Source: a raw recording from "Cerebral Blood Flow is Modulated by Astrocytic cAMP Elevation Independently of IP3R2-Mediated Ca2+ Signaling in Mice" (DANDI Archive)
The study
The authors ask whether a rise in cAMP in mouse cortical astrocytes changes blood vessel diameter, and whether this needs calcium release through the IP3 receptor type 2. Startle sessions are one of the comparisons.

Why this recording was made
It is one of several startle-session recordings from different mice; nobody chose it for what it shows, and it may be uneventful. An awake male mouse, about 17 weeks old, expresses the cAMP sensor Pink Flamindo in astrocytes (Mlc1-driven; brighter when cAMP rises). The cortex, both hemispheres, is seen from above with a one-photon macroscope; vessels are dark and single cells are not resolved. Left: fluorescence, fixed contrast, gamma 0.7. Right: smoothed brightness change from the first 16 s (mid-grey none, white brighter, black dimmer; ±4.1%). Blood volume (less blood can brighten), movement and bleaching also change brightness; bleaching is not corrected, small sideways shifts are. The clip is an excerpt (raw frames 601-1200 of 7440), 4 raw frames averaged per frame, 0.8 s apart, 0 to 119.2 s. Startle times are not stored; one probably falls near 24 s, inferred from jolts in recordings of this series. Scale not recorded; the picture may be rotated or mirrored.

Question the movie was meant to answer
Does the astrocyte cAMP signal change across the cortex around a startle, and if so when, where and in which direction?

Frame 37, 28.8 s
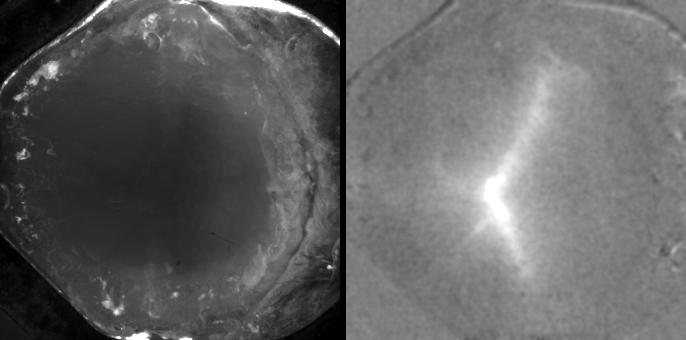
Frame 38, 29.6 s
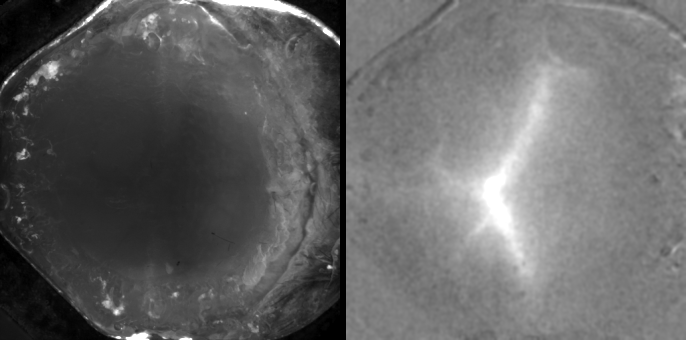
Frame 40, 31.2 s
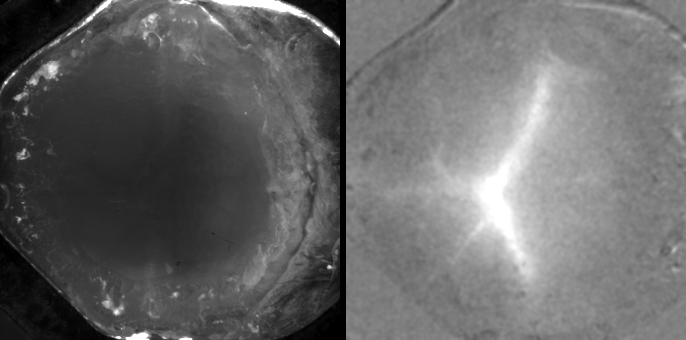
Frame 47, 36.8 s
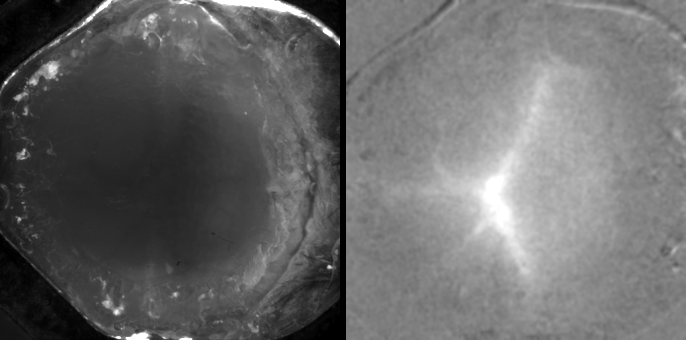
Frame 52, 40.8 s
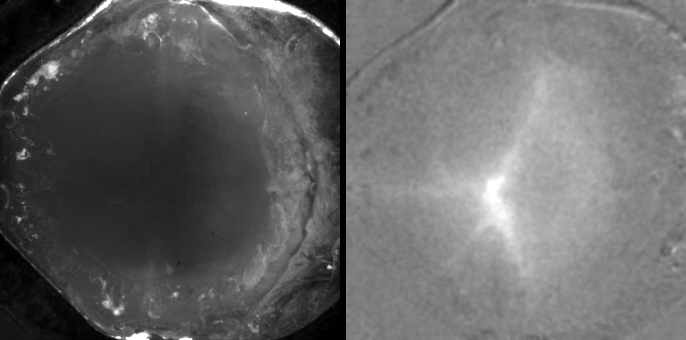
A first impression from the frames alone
Slow lightening beyond the sinuses turns into an arc around a dimmer centre. Seen: this tissue reaches about 1.2-1.5% by 33-39 s, while the two hemispheres match each other near 0.4-0.5%. From about 43 s it splits into a lighter arc and a less bright centre beside the junction, fading over the next minute and brightest in its upper part. Established: Mlc1 is also expressed in Bergmann glia, and arousal-linked noradrenaline activates those cells in other work. Inference: the arc could be cerebellar glia with a stronger or better reported cAMP response, and the centre could be colliculi or tissue where more blood masks it. Regional sensor level, optics or slow capillary recovery could give the same arc. A cAMP response outside the cortex would go beyond the study's cortical question.

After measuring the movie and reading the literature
Back of brain brightens slowly after startle
After a probable startle, tissue at the back of the brain that looks like cerebellum slowly brightens for tens of seconds, more than the cortex does, in five of five mice filmed once each; whether this is a cAMP rise in support cells or a slow change in blood is untested.

What is missing comes first: nothing here separates cAMP from blood. That needs a cAMP-insensitive sensor or simultaneous haemoglobin reflectance. There is no histology, no stored startle time and no movie without startle.

When a mouse is startled, noradrenaline reaches much of the brain; astrocytes answer with fast calcium and, if the drive lasts, slower cAMP. The first reader saw tissue behind the cortex brighten slowly into an arc around a dimmer centre and suggested cerebellar glia.

The slow brightening is real: about 1.3-1.4% by 33-39 s, fading over the next minute, while an extracranial corner stayed flat. The hemispheres do not match, as claimed; one was nearly twice the other. The dimmer centre is small, appears only after about 40 s, and is partly enlarged by a camera pedestal.

The band recurs in all four other startle movies, so five of five mice, one event each. The arc shape does not: elsewhere the band is filled and lies over bright lobes that look like cerebellum. The arc is best read as this band beside the fading blood-like Y, with a gap between.

The band follows fast brain-wide fluctuations, presumably mostly blood, at 0.8-1.6 times hemisphere size, yet late on it is 2.7-13.7 times larger. Fitting hemispheres and sinus together still leaves a late excess in five of five, weakest in ...214. So it is not a same-time copy of the blood-like signal.

Several results speak against going further. The hemisphere signal plus its own slowed copy fits 81-96% of the band's variance in all five, which a slow vessel response or a slow glial response would both give. Dark vessels brighten most during startle in three of five bands; later this weakened in two and persisted in ...209. The sinus clearly uncoupled from the band in two of five; in the main movie and ...209 it stayed bright. The largest band, ...213, came with a lasting shift, blur and rim brightening. Frame averaging cannot create the change, but the top-down view mixes in overlying blood and the short baseline limits absolute levels.

The nearest paper opened, PMC6981284, saw Pink Flamindo rise in cortex only after prolonged noradrenergic drive, not after an air puff. Bergmann glia do show noradrenaline-dependent calcium (PMC7710743), and inert GFP can give signals of sensor size (PMC12119086). I found no report of startle-evoked cerebellar astroglial cAMP, but the source paper itself could not be read. What is left as new is the repeated slow posterior signal; cAMP as its cause is a one-in-three reading.

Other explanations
SLOW LOCAL LOSS OF BLOOD OR OXYGENATION CHANGE (about 40%). For: excitation and emission are absorbed by haemoglobin; the vessel signature persists in ...209; sinus remains bright in main and ...209; the lagged-copy fit works in 5 of 5; inert GFP shows heterogeneous signals of sensor size (PMC12119086). Against: same-time gain is too small in 5 of 5, and late vessel signature is weak in 4 of 5, though only about half of those four are informative. A capillary change with its own time course fits all of this.
REGIONAL SENSOR LEVEL OR OPTICS (about 10%). For: the band is brighter at rest in 5 of 5. Against: the ratio survives pedestal removal while fast gain is near 1. Different sensor fraction could scale a global cAMP rise.
TILT, DEFOCUS, MOVEMENT, pH (about 15%). For: the largest band (...213) has a lasting 0.2 px shift, 1.2% sharpness loss and a 1.2% rise in the bright rim; main loses 0.3% sharpness. Against: ...214 and ...210 have no lasting shift or sharpness loss. pH is untested.
DIMMER CENTRE: best read as a gap, probably midbrain roof or the sinus-shaded strip, seen as the blood-like Y fades and the posterior band remains; partly enlarged by the pedestal. A collicular response is not needed.

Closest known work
NEAREST: PMC6981284 (opened, passages read): two-photon Pink Flamindo in mouse cortical astrocytes. Same: sensor, startle, slow cAMP that needs prolonged noradrenergic drive. Differs: cortex only, cells resolved, and a 10 s air puff gave no significant cAMP rise. Left as new: a slow posterior, probably cerebellar, Pink Flamindo signal after startle, cause untested.
PMC7710743 (opened, passages read): alpha-1A-adrenergic, vigilance-dependent calcium in Bergmann glia, correlated with cortical astrocytes. Same: arousal acts on cerebellar glia. Differs: calcium, not cAMP.
PMC12119086 (opened, passages read): haemodynamic occlusion gives regionally varying sensor-like signals. Same: main confound. Differs: inert GFP in cortex.
PMC10487464 (opened, passages read): macroscope vessel imaging in awake mice with startle-like vascular responses. Differs: no cAMP or cerebellar result in the passages read.
PMC5544736 (abstract only, not opened): the sensor.

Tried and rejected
Pedestal as the whole cause: rejected; band and trough survive. Lateral movement: rejected in main and ...210. Band as a same-time copy of hemisphere or sinus signal: rejected in 5 of 5, though subtraction is imperfect (over-subtracts at 24 s in main and ...209; early residual in ...213). Band as a delayed copy of the shared signal: NOT rejected. Arc as a repeated shape: rejected, 1 of 5. Averaging and display: four-frame averaging (0.8 s) cannot make a change lasting tens of seconds, and it is present before my pedestal correction. The excerpt starts after 600 unseen frames and uses a 16 s baseline, so drift or recovery from earlier events could shift levels, but not create the step after about 24 s. Top-down projection merges depths, so blood above the tissue is mixed in. Four searches for cerebellar astroglial cAMP imaging in vivo found none; they cover titles and abstracts of open papers only.

